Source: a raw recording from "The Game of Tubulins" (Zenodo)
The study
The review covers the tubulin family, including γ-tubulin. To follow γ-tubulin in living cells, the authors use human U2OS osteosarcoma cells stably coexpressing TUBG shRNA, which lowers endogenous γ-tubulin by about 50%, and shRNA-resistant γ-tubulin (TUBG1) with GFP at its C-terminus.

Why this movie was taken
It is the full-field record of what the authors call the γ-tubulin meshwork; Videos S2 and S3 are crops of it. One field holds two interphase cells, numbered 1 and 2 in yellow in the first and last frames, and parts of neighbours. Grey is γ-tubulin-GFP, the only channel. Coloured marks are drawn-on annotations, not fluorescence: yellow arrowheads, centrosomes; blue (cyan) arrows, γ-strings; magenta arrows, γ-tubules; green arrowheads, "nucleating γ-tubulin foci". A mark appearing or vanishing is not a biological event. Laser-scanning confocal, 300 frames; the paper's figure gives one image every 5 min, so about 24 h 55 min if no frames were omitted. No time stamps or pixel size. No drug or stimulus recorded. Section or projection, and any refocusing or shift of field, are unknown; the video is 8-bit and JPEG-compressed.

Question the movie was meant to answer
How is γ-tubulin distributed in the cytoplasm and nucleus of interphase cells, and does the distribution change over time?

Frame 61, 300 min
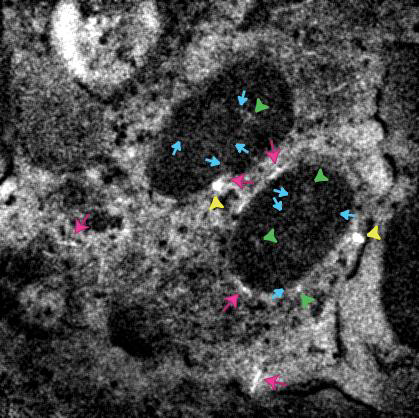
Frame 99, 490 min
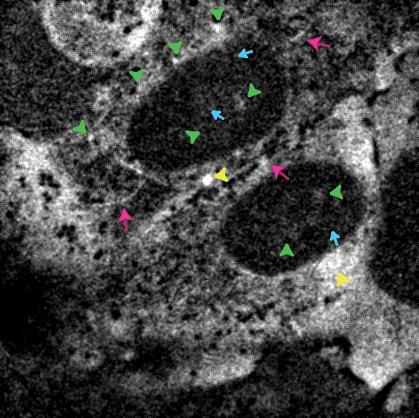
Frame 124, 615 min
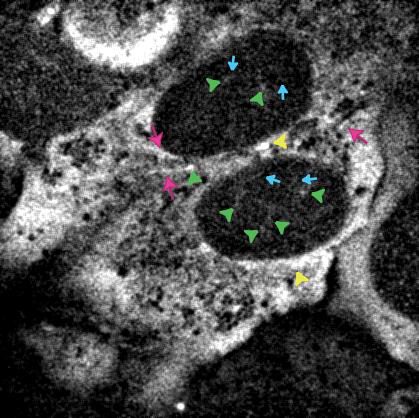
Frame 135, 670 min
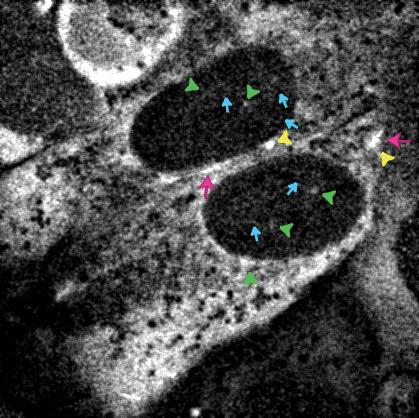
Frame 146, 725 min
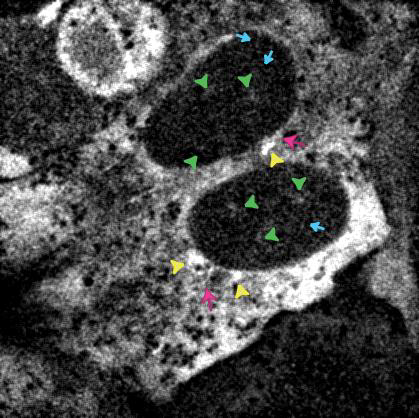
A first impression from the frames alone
The lower cell's centrosome seems to travel about half way round its nucleus, at first with the nucleus and then without it, before reversing. Seen: the spot is on the nucleus's right flank at 255 min, lower right at 380 min, beneath the nucleus at 555 min, lower left at 775-850 min and near the left end at 935-980 min. The nuclear long axis turns from steep to nearly horizontal in the same sense up to about 600 min, then hardly turns while the spot continues. After 980 min the marked spot lies back beneath the nucleus (1110 min), and the spot on the facing edge later moves in that reversed sense. The notes describe these steps singly. Known: centrosomes in this line move round the envelope, and lowering TUBG1 reduces the motion (PMC10488117). Inference: an early phase in which nucleus and centrosome turn together, then sliding along the envelope, then a reversal. Weak point: the spot is lost between about 600 and 720 min and its marks jump, so identity is not continuous.

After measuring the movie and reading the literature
Centrosome slides around a mostly still nucleus
In both cells of this one movie a bright centrosome-like spot slides along the nucleus farther than the nucleus itself turns, and in one of them it appears to go about half way round in 16 hours and then partly back, although that spot is lost from view for long periods.

What could not be tested comes first: there is one movie, no centriole or envelope label and no known depth, and the key spot is lost for two long periods. The claim is therefore narrow. In 2 of 2 cells a centrosome-like spot moved along the nucleus farther than the nucleus turned; in 1 of 2 it seemed to go half way round and partly back.

In the lower cell I segmented the nucleus in every frame and unrolled the band just outside it, with the authors' arrows masked. A compact spot approaches the right flank and then creeps clockwise: below right by 7 h, beneath the nucleus by about 9.5 h, lower left by 13 h, near the left end by about 15.8 h, about 175° in all. It then returns about 65° by about 20 h and is lost.

The first reader's order does not hold. Faint foci and texture inside the nucleus serve as landmarks, and the registration recovered known rotations within 3° in 7 of 7 windows of this nucleus. In the first phase, 2.5-6 h, the spot moves 45° while the nucleus does not follow. Between about 6 and 10 h the nucleus turns 30-42° clockwise and the spot about 65°. Later the nucleus turns 6-17° with the spot and 6-15° back. Nuclear turning thus explains a quarter to a third of the sweep. In the upper cell the spot moves about 72° the other way in two hours while its nucleus turns about 6°, measured less surely. Whether the envelope itself turns is not shown.

Identity is the weak part. The spot is not distinguishable from bright cytoplasm at about 7-9 h and is weak at about 10-12.5 h. Steady speed across the first gap supports one body. From 18.4 h a second, brighter spot lies on the opposite side of the same nucleus, below the cell boundary, so the facing-edge motion belongs to a second body. Both drift in the same sense, but at unequal rates and without shared fluctuations, so I do not claim coordinated motion. Transient centriole splitting is known in U2OS.

The source review says that centrosome positions are constantly changing. The same laboratory later stated, in this line, that centrosomes move around the nuclear envelope, and that lowering TUBG1 reduces the motion. Reversible movement at the nucleus is known in late-G2 U2OS cells. What is left is one long path with sliding separated from nuclear turning: a new example of known behaviour, with no mechanism tested.

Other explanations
1. Nuclear rotation carries the spot. For: interior and long axis turn about 30-42° clockwise in f75-120 and by smaller amounts in the spot's sense later. Against: a quarter to a third of the sweep at most, and no turn in the spot's sense in f31-73. Likelihood as main cause 0.07.

2. Different bodies are seen in turn as they enter and leave the focal plane. For: long losses, a second spot, marks that jump. Against: angular continuity. Likelihood for at least one link in the early-to-late chain 0.35.

3. Drift, shape change or geometry. For: angle about the centroid of an elongated nucleus distorts rates; arc length was not measured; motion above or below the nucleus would be misread in a single plane or projection. Against: angles are nucleus-centred and the two cells' spots move in opposite senses. Likelihood that it makes the path 0.03.

4. The late lower spot is a non-centrosomal γ-tubulin aggregate. For: no centriole label; upper spot brighter (125 against about 90). Against: compact, long-lived, marked as a centrosome by the authors. Likelihood 0.15.

5. In f222-243 a perinuclear shell turns around the chromatin, carrying both spots. For: same sense on opposite sides. Against: unequal rates, detrended r 0.12, 9° nuclear turn in the same sense. Likelihood 0.07.

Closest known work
Nearest: PMC10488117 (opened), same line, construct and laboratory. States that the interphase centrosome 'often moves in close proximity to and around the nuclear envelope', citing The Game of Tubulins. Tracks of 125 or 300 min on z-projections; TUBG1 loss reduces motion and leaves centrioles following the envelope. Same phenomenon. Left as new: one day-long path with a reversal, and sliding separated from nuclear turning by intranuclear landmarks.

PMC7262599 (passages opened): U2OS late-G2 centrosomes separate along the nuclear envelope and move back together when Eg5 is inhibited. Same reversible movement at the nucleus; differs in cell-cycle stage, arrest and drug.

PMC5918241 (passages opened): interphase centrioles transiently split and rejoin in several lines including U2OS. Relevant to the two-spot period; not about orbiting the nucleus.

PMC2850381, PMC10791920 and PMC7290758 (search results only, checks, not opened): nucleus-centrosome positioning by BICD2/dynein in G2, by LINC in prophase, and Golgi-centrosome association.

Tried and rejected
Coordinated orbiting of the two opposite spots was tested and not supported. Unguided peak detection round the envelope was too noisy. Guided tracking confirmed the early and upper spots against control windows, but not the gap frames.

Measurements against or inconsistent with the reading: registration f66 to f96 gave only -12° (weak, 0.27) where foci gave about 18°; f166 to f186 gave +4° (0.24) and f206 to f221 gave -8° (0.36), opposite to the foci or axis trend; the left-to-lower focus line changed about 17° in the late phase, more than registration found. The upper-right focus was not reliably the same after about f180.

Five-frame averaging, smoothing and filling of masked arrows were used for foci and the kymograph; annotation masking can hide a spot in a few frames but cannot make a moving one, and spots were checked in unaveraged frames. Omitted frames or refocusing in the deposited video cannot be excluded and would affect timing and the gaps. Brightness was not used to judge splitting (8-bit, compressed). The first kymograph attempt gave no output and was rerun. Two searches on nuclear rotation returned nothing closer.

